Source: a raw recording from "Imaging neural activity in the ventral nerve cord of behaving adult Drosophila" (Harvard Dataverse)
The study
The authors open the dorsal thorax of adult Drosophila to image nerve cord neurons by two-photon microscopy while the tethered fly moves its legs on an air-supported ball.

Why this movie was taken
It is one whole trial of many, collected to assess the functional properties of DNa01, a pair of descending neurons whose activity was uncharacterized. A split-GAL4 line (SS00731) drives GCaMP6s (cyan, calcium) and tdTomato (red, activity-independent) in an adult female; overlap is white. Left: x-z cross-section of the neck connective, cutting the axons; 0.208 µm/px horizontally, vertical is depth (scale unknown, spots elongated by the optics). Spots are not individually identified and may include other axons; the fly's left and right are unrecorded. Changes shared by both colours suggest tissue motion, which is uncorrected. Right: simultaneous infrared side view, one snapshot per frame, with computed yellow tint where pixels moved; black where video is missing (before 0.8 s). Steps and walking direction are not resolved. 300 frames, 0.821 s apart, 0-245.4 s, each the smoothed mean of 2 scans at fixed contrast. Behaviour is spontaneous apart from air puffs at 142.6 and 144.8 s. No control group.

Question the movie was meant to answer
Does calcium in these axons change over the trial, do the axons change together or separately, and is there any relation to the fly's movements or the puffs?

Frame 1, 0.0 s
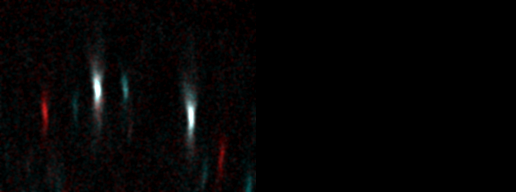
The neck connective is the cable through which descending neurons carry commands from the brain to the leg and wing circuits of the ventral nerve cord. DNa01 cell bodies lie in the brain, with one neuron per side, and their axons are cut in cross-section here. When an axon fires, voltage-gated channels admit calcium, which binds GCaMP6s and brightens it. That signal rises within fractions of a second but fades more slowly, so it smooths over individual spikes. tdTomato ignores calcium and so shows whether an axon has merely shifted in the imaging plane. The trial asks whether these axons become active, together or separately, as the fly moves or receives puffs.

At the start, two axon profiles about 19 µm apart carry strong GCaMP6s and tdTomato together. They are plausible candidates for the left-right DNa01 pair, though nothing here identifies them. Two profiles lateral to them show mainly tdTomato, suggesting low calcium or little GCaMP6s, while several fainter ones, including one between the bright pair, show mainly GCaMP6s. These may be other axons in the driver line. Brightness in one frame mixes expression, focus and calcium, so it cannot tell us whether any axon is firing. The fly's behaviour is still unknown because its video has not begun.

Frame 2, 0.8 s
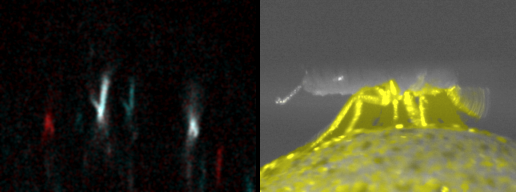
The fly is probably moving its legs on the ball as its neck connective shifts. In the first available video, the motion tint covers the legs and patches of the ball's surface, which suggests the ball is turning. This snapshot cannot separate walking from other leg movements, or show when the movement began.

In the connective, the bright axon of one side and its GCaMP6s-rich neighbour take on the same tilted, forked shape, and the lateral tdTomato-rich axon on that side also splits and spreads. Several profiles move together by about half a micron to a micron sideways and also in depth. Axons do not branch in under a second, so the forks probably come from tissue moving during or between the two averaged scans. Leg and body muscles probably tug on the exposed cord.

Both bright axons lose peak tdTomato, and to a lesser degree GCaMP6s, as blur or defocus would produce. There is therefore no clear evidence that calcium rose or fell in either axon, though motion could hide a small change.

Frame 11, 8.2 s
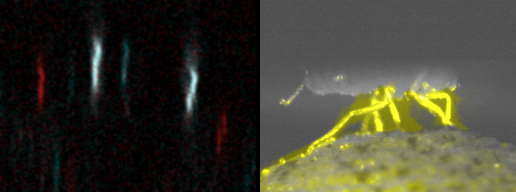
The fly keeps moving its legs, then takes up a different posture, and the connective is displaced with it. From 1.6 to 6.6 s the leg positions vary and the ball usually carries motion tint, consistent with walking. By 8.2 s one leg stretches far along the ball, others are sharply bent, and the upper ball shows less tint. The fly has perhaps paused or begun another leg action, such as grooming, but one snapshot cannot decide.

The axons repeatedly double, fork or, at 1.6 s, form a loop, with similar distortions in tdTomato-rich and GCaMP6s-rich axons. This strengthens the tissue-motion explanation. By 8.2 s all the main profiles have shifted together in depth, beyond their earlier range, and look straighter. The body adjustment probably lifted or pressed on the cord.

One bright axon, the one farther from the GCaMP6s-rich neighbour, loses about 30% of its GCaMP6s relative to tdTomato between 2.5 and 4.1 s and regains it by 5.7 s, while its partner stays high. Cord motion should affect both labels alike, so this is probably a brief, one-sided fall in calcium while the legs keep moving. It lasts only two or three samples during heavy distortion, so it is a tentative sign that the two axons can act separately. No joint change accompanies the movements yet.

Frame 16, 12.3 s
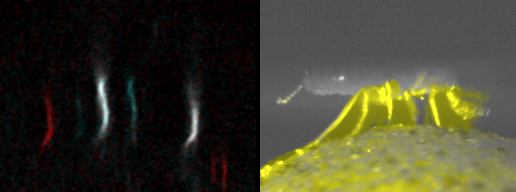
The fly stops turning the ball, then starts again, and calcium in both bright axons appears to follow. From 9.0 to 10.7 s the ball is nearly still and most legs stand, while legs at one end are raised clear of the ball and keep moving. They are probably forelegs, rubbing or reaching, so this looks more like grooming than complete rest.

Over these seconds both axons lose GCaMP6s relative to tdTomato, turning from GCaMP6s-rich to tdTomato-rich by 10.7 s. Tissue motion should affect both labels alike, so a joint fall in calcium is the better explanation, with GCaMP6s fading gradually as firing drops. When the legs and ball move vigorously again at 11.5 s, one axon seems to recover first, and by 12.3 s both have. The GCaMP6s-rich neighbour shows no matching dip.

This is the first sign that the pair is more active during walking-like movement, but it is a single cycle. The axons fork or bend again as movement resumes, supporting the tissue-motion explanation.

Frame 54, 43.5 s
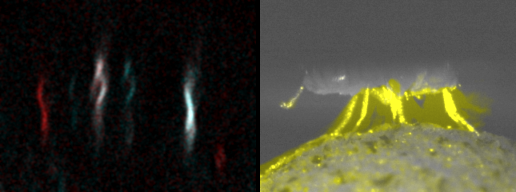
The fly spends most of this interval moving its legs and the ball, and both bright axons keep high calcium during that movement. Their GCaMP6s is strong relative to tdTomato at 17.2 and 23.0 s, and a one-sample stop of the ball at 30.4 s brings no clear dip. From 36.9 to 39.4 s legs and ball are completely still, with no raised legs, and both axons lose GCaMP6s step by step, by roughly 30 to 40% relative to tdTomato by 40.2 s. This is a second joint fall in calcium, now during true standing, so the link with walking-like movement no longer rests on one cycle. A decline over about four seconds fits reduced firing read through slowly fading GCaMP6s.

Legs and ball move again at 40.2 s, when both axons are near their lowest, and both start to recover at 41.0 s. By 43.5 s the axon far from the GCaMP6s-rich neighbour has regained strong GCaMP6s, whereas its partner, after a partial recovery, is still tdTomato-rich. The two can therefore differ, perhaps because one recovers later or because steering or leg use drives the two sides unequally; this view cannot show turning.

At 32.8 s whole sets of axons appear doubled by about 3 µm, but standing leaves them straight and single, confirming that body movement displaces the cord.

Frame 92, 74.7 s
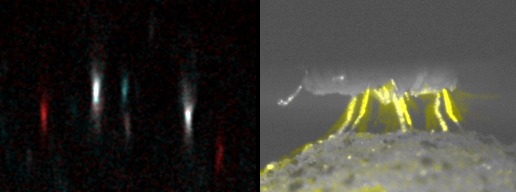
Both bright axons go through a third joint fall of calcium when the fly stops, then recover one well after the other. During vigorous leg and ball movement at 48.4 s, the axon that lagged at 43.5 s has caught up and both are GCaMP6s-rich. While the fly stands from about 50 to 57.5 s, both decline steadily to tdTomato-rich, while the neighbour between them keeps its GCaMP6s. That contrast argues against a general loss of signal through motion or focus.

A burst of leg and ball movement at 58.3 s doubles the whole set of axons by 3–4 µm, and the axon far from the neighbour begins to regain GCaMP6s. It is strong by 60.8 s and stays so through a brief stand at 61.6–62.4 s. Its partner remains at its lowest through the same movements until 64.0 s, climbs from 64.9 s and reaches its earlier level by about 73 s. A lead of roughly six seconds is too long to come from sampling or GCaMP6s kinetics alone. The same order after two stops suggests that each axon receives partly separate drive, perhaps through steering or unequal leg use. Different firing thresholds or GCaMP6s levels could also explain it.

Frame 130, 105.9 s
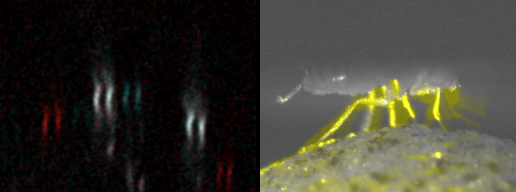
The fly stands for about ten seconds, moves, stops briefly and moves again, and calcium in the two bright axons falls and recovers out of step. During standing from 79.6 s, the axon beside the GCaMP6s-rich neighbour loses GCaMP6s faster, and both are tdTomato-rich by 85.4 s. A brief shift of the legs to a new stance at 87.0 s is followed by a small rise in the far axon alone, so a postural adjustment may recruit one axon slightly. Once the legs move vigorously, the far axon is strongly GCaMP6s-rich by 92.0 s, whereas the near one gets there only at about 95 s.

Both lose GCaMP6s in a short stand at 96.1–97.7 s, and this time the order reverses. As movement restarts at 98.5 s, interrupted by one still sample at 100.2 s, the near axon recovers at once while the far axon stays tdTomato-rich until 101.0 s, rejoining it by 102.6 s. This reversal spans several samples, so it weakens a fixed difference in threshold or GCaMP6s level as the whole explanation and favours partly separate drive, perhaps related to steering. By 105.9 s both carry GCaMP6s again. All main axons are doubled by about 2–3 µm then, so the cord itself has moved between scans.

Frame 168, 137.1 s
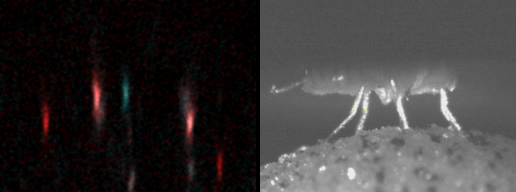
The fly goes from vigorous leg and ball movement, with one short stop, into its longest standing period so far, and calcium in both bright axons falls and stays low. In the stop at 112.5–114.1 s both axons dip together, and both largely recover as the legs move from 114.9 to 117.4 s. From 118.2 s legs and ball are still. Both axons are tdTomato-rich by 121.5 s, reach about half their moving ratio of GCaMP6s to tdTomato by 125.6 s, and stay low in every frame to 137.1 s. The axon between them keeps its GCaMP6s, so focus or bleaching is an unlikely cause. The low state probably reflects reduced firing sustained for as long as the fly stands, rather than a brief dip after stopping.

At 127.3 s the fly makes a small change of stance, after which one leg is folded under the body. Neither axon shows more than a slight change in the seconds that follow. Small postural adjustments therefore do not reliably recruit the far axon.

Standing again leaves the axons single and straight. The fly is therefore in a quiet, low-calcium state shortly before the first puff.

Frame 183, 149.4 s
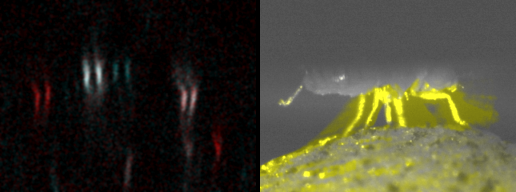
The fly leaves its quiet stance around the second puff, and both bright axons then leave their low-calcium state, one ahead of the other. The first puff, at 142.6 s, brings only faint tint, perhaps from the air itself, and at 143.7 s legs and ball are still and both axons remain tdTomato-rich. The first puff alone thus evokes no clear movement or calcium rise for about a second and a half, though it could still prime a later response.

Motion tint covers much of the ball in the 144.5 s frame, which includes the second puff, and the legs move vigorously at 145.3 s, when both axons have gained little GCaMP6s. The axon beside the neighbour rises first, clearly by 146.1 s. Its partner is only partly recovered at 147.0 s and lags again through 149.4 s. The neighbour between them shows no matching rise. Movement is therefore seen before the strong calcium signal, but slow GCaMP6s kinetics could hide earlier firing. Since movement accompanies the rise, puff-driven and movement-related input cannot be separated.

The near axon's lead here again weakens a fixed far-axon lead. All main axons bend or double when movement is vigorous, as the cord is displaced.

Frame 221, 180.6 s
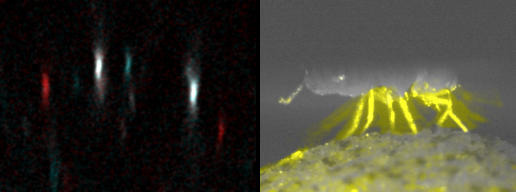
The fly keeps moving its legs and the ball at most times, and both bright axons are mostly GCaMP6s-rich, but calcium falls in a bout when only the raised legs move. The far axon overtakes its partner during vigorous movement and is the richer one by 156.0 s. Both remain strong at 160.0 s, when the ball is nearly still and the legs move little; that slowing lasts one sample, too short for GCaMP6s to fade.

From 165.8 to 169.1 s the ball is still and most legs stand, while legs at one end, probably forelegs, are lifted clear of the ball and keep moving, as in grooming. Both axons lose more than half of their GCaMP6s relative to tdTomato over these seconds, while the neighbour keeps its own. This repeats the fall seen around 10.7 s, so walking-like movement, rather than leg movement in general, seems to go with high calcium. Both are still tdTomato-rich at 169.9 s because the legs and ball have only just resumed.

Recovery is again unequal. The far axon has risen by 170.8 s and is strongly GCaMP6s-rich at 175.6 s, when the near one is still tdTomato-rich; both are strong by 180.6 s. This is a tendency for the far axon to lead, not a rule, consistent with partly separate drive. This cycle began more than 20 s after the last puff, so a fresh puff is not needed for recovery.

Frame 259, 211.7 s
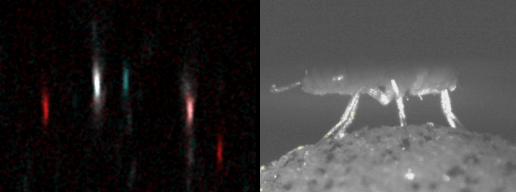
The fly ends a long bout of leg and ball movement in standing, and both bright axons lose calcium, but one then recovers without its partner. Both stay GCaMP6s-rich during vigorous movement through 196.2 s. A short stop of the ball at 199.5–200.3 s lowers both, so they are paler at 201.1 s although the legs have just started again, one stretched straight out clear of the ball. They partly recover by 202.8 s, then decline as the fly stands from 203.6 to 209.4 s. The axon beside the neighbour declines less and later than the far one, which is clearly tdTomato-rich by 206.8 s.

A brief stance change at 210.2 s, with the ball moving too, leaves a leg folded under the body. The near axon gains GCaMP6s then and is still edging up in the following still samples to 211.7 s, while the far axon keeps falling. Because the near axon rises after the movement has stopped, leftover calcium is not a sufficient explanation, and it is probably still firing as the fly stands. The near axon can thus be active without its partner, which further weakens a fixed far-axon lead and supports partly separate drive.

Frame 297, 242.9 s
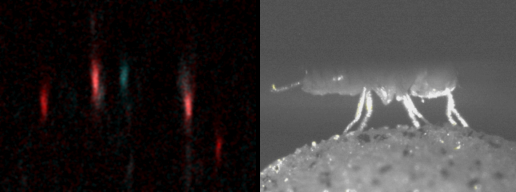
The fly moves its legs and the ball vigorously with short stops and then stands, and calcium in both bright axons rises and falls with it. As movement restarts at 213.5 s the near axon peaks while the far one is still tdTomato-rich. The far axon has joined its partner by 216.7 s, and neither falls much during a brief stop at 219.2–220.0 s. At 222.4 s it is the richer of the two. By 227.3 s it has turned slightly more tdTomato-rich although the legs still move vigorously, so the balance between the two axons shifts within minutes of the same kind of activity, and even within a single bout. This fits partly separate drive on top of a shared movement-related input, though steering remains a guess.

At 229.1 s the ball is nearly still while legs at one end are raised and moving, probably forelegs in a grooming-like action, and both axons are already losing GCaMP6s. The fly is standing from about 230 s. Both are tdTomato-rich at 232.3 s and become more so by 238.0 s, probably as firing drops and GCaMP6s fades. They stay low through 242.9 s in an unchanged stance, while the neighbour still shows GCaMP6s.

Near the trial's end, both axons are thus usually high during vigorous movement and low in sustained standing, with exceptions. This correlation cannot show whether they drive movement or report it.

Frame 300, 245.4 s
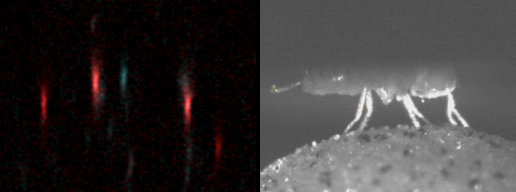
The fly stays in the same stance to the end of the trial, with legs and ball still, and both bright axons remain in their low-calcium state. They are steadily tdTomato-rich while the axon between them keeps its GCaMP6s, so this last standing period adds about two and a half seconds without a spontaneous joint rise.

Two faint, deeper profiles brighten at 243.8 s and are dim again at the next sample. Both labels brighten together, so this is probably structures slipping through the imaging plane rather than firing. The main axons barely shift, so any such movement was local.

Across the trial, calcium in the pair changes repeatedly, mostly together but sometimes unequally, and usually follows vigorous leg movement. The puffs preceded one such rise but were not needed for the others. Whether these axons are DNa01, and whether they cause movement, remains untested here.

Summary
Descending axons carry brain commands through the neck connective to leg and wing circuits. Firing admits calcium, which brightens GCaMP6s and fades slowly, while tdTomato stays independent of activity. Two bright axons about 19 µm apart, plausibly the DNa01 pair, alternate between GCaMP6s-rich and tdTomato-rich states. They are usually high while legs and ball move vigorously (12.3, 105.9, 180.6 s). They fall when the ball is still but raised legs keep moving, as in grooming (around 10.7 s and 165.8–169.1 s), and fall over seconds in standing (38.6, 54.2, 85.4 s). They stay low in the long stand from 121.5 s until after the first puff, which brings no clear movement or calcium rise for about 1.5 s. Movement starts around the second puff; the near axon rises by 146.1 s and the far one more slowly. Later cycles occur without fresh puffs, and the trial ends in standing with both axons low (232.3–245.4 s). The axon between them keeps its GCaMP6s, so bleaching or focus is an unlikely cause. Doubled or bent profiles in both labels show that the moving body displaces the cord.

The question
The movie answers partly. Calcium in the two bright axons clearly changes: compare 180.6 s with 245.4 s, where GCaMP6s falls while tdTomato persists. Their GCaMP6s/tdTomato ratio is about twice as high during ball movement as with the ball still, and it follows movement best at a delay of roughly 1–2 s, as slow GCaMP6s would produce. They mostly change together (correlation about 0.7), but differ for seconds at a time, as at 58–65, 91–94, 98–101, 170–180 and 211–213 s. Apparent mismatches at 160.0, 169.9 and 201.1 s coincide with or directly follow brief stops or raised-leg movement. The puffs preceded one rise, but movement accompanied it, so a puff effect cannot be separated. Axon identity, walking direction, the exact order of firing and movement, and causation remain unresolved in this single, uncontrolled trial.

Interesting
1. The axons often recover unequally. The far axon leads by several seconds after 58.3 and 169.9 s, the near one at 98.5–101.0 and 211.7 s. Each may receive partly separate drive. In other work DNa01 firing precedes turns toward its own side, and an example DNa01 cell hyperpolarizes when the fly briefly stops (PMC12279373); left-right differences in its calcium track rotation (PMC12778575). I am confident of the difference here, but steering is a guess for this trial. Comparing left-right GCaMP6s/tdTomato ratios with ball rotation, then activating one axon, would test it.

2. Raised-leg movement with a still ball accompanies falling calcium (near 10.7, 165.8–169.1 and 229.1 s). The axons may be recruited by walking-like actions rather than by leg movement in general. I have moderate confidence, because there are only three such episodes and simply stopping walking would give the same fall. Faster imaging with leg tracking, scoring walking and grooming separately, would test this.

3. The neighbour stays GCaMP6s-rich with little tdTomato, without following the pair, while the lateral axons are mainly tdTomato-rich. The labelled axons may differ in activity or reporter expression. The label difference is clear, its cause unknown. Single-cell labelling, staining for both reporters, and depolarizing the axons to reveal maximal GCaMP6s would separate these.

